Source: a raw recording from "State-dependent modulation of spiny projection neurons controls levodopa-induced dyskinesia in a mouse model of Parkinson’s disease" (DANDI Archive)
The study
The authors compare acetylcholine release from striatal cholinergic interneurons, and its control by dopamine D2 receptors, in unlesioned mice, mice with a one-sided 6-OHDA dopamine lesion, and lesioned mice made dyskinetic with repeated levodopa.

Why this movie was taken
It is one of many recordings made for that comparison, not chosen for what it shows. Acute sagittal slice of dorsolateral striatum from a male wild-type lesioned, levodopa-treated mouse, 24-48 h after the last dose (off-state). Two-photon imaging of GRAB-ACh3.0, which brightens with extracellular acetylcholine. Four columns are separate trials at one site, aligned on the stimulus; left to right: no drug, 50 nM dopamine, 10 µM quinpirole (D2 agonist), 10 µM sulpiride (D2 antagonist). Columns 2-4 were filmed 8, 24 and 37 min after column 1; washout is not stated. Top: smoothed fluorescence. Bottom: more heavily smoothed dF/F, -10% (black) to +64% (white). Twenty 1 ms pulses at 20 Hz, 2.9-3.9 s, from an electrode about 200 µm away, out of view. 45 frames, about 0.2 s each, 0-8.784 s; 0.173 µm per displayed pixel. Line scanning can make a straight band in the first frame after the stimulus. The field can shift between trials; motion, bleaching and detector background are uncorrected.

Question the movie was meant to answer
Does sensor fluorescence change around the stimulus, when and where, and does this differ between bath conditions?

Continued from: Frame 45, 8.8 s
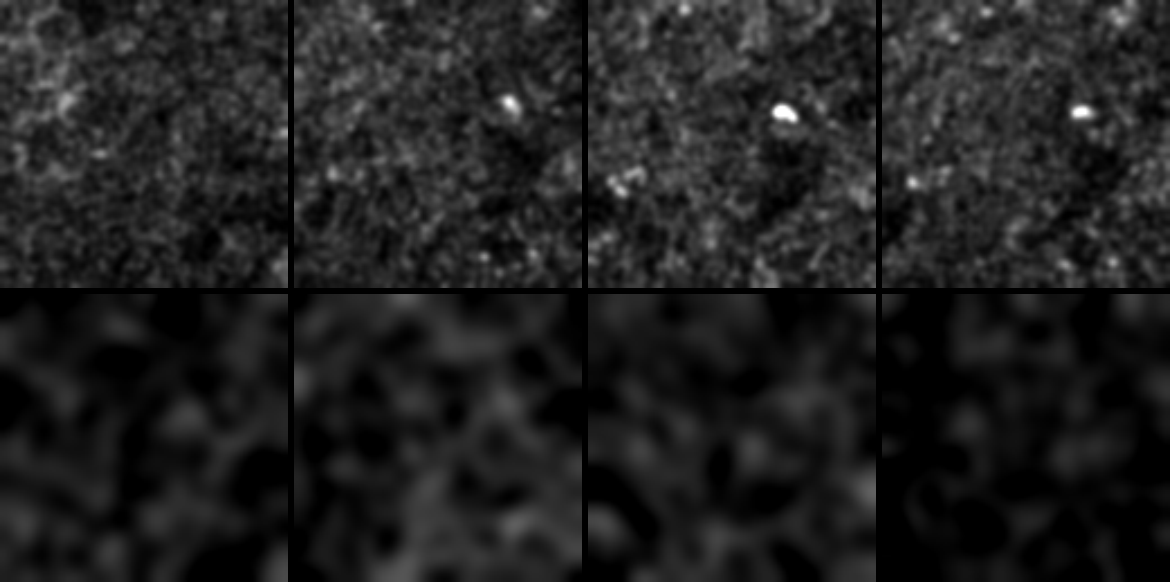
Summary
Cholinergic interneuron axons release acetylcholine throughout the striatal neuropil, acetylcholinesterase clears it, and D2 and muscarinic receptors can restrain release. GRAB-ACh3.0 reports the balance. From 0 to about 1.2 s every trial dimmed by 5–8%, probably early bleaching. One local sulpiride patch at 0.8 s, far above the flicker, may be spontaneous release.

At 3.0 s, as the train began, mean dF/F jumped to about 32% without drug and 36% under sulpiride, 19% in dopamine and 5% in quinpirole. The signal stopped climbing by 3.2 s and was falling by 3.4–3.6 s, before the last pulse, so clearance had overtaken release; depressed terminals and muscarinic feedback are probable causes. It fell to about 5% or less by 4.0 s and 3–4% or less by 4.2–4.4 s, including a small whole-field rise in quinpirole of uncertain cause. No second release phase is established by 8.8 s. Late below-baseline signal, largest under sulpiride but shared by no drug and quinpirole, fits bleaching with drift better than a cholinergic pause.

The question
Yes for this site, with limits. Fluorescence rises at 3.0 s, peaks at 3.0–3.2 s, and fades from 3.4 to 4.4 s. The rise is widespread and strongest in a hotspot clear in no drug and sulpiride and weaker in both agonists. From 3.0 to 3.8 s no drug and sulpiride exceed dopamine, which exceeds quinpirole in every frame. Other 20 Hz recordings in this dataset, from another dyskinetic mouse and a lesioned mouse without levodopa, also show both agonists well below no drug and sulpiride; in the dyskinetic one, quinpirole overtakes dopamine from 3.4 s, so the agonist order is not general. This fits working D2 restraint. No drug tracks sulpiride here, whereas in two unlesioned recordings sulpiride held a signal that otherwise faded during the train, which fits little D2 tone after the lesion. Fixed drug order, unstated washout, a depth difference for the no-drug trial, clipped peaks and drift prevent a firm conclusion; recovery in the last trial argues against simple run-down.

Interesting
1. The drugs differ most at the first pulse. In tissue scanned within roughly 50 ms of onset, no drug and sulpiride are already near plateau, dopamine lower, and quinpirole almost unchanged until later pulses. D2 activation may lower initial release probability. Pattern: fairly confident, and repeated in the other dyskinetic recording; mechanism: moderate. Test with faster line scans, paired pulses and changed calcium.

2. The evoked signal has a reproducible hotspot, at the site that also held the 0.8 s sulpiride patch. It could mark dense cholinergic varicosities or proximity to recruited fibres. Sensor is brighter there, and uncorrected detector background exaggerates dF/F where sensor is bright, explaining part of the contrast. Location: fairly confident; cause: low. Test by moving the electrode, applying saturating acetylcholine, subtracting background and staining for ChAT or VAChT.

3. The response fades during the train even under sulpiride, so D2 feedback is unlikely to be the main cause. Terminal depression or muscarinic autoreceptors could explain it. Fade: fairly confident; mechanism: low. Compare single pulses with trains and block autoreceptors, using a sensor that does not share their binding site, because muscarinic antagonists also block GRAB-ACh3.0 (PMC9363114).

4. A thin elongated profile beside the dark area in sulpiride is present before the train and brightens from 3.0 to 3.6 s. It could be a sensor-bearing neurite exposed to acetylcholine; its dopamine counterpart changes little. Low to moderate confidence. Test with a structural label and repeated trains.

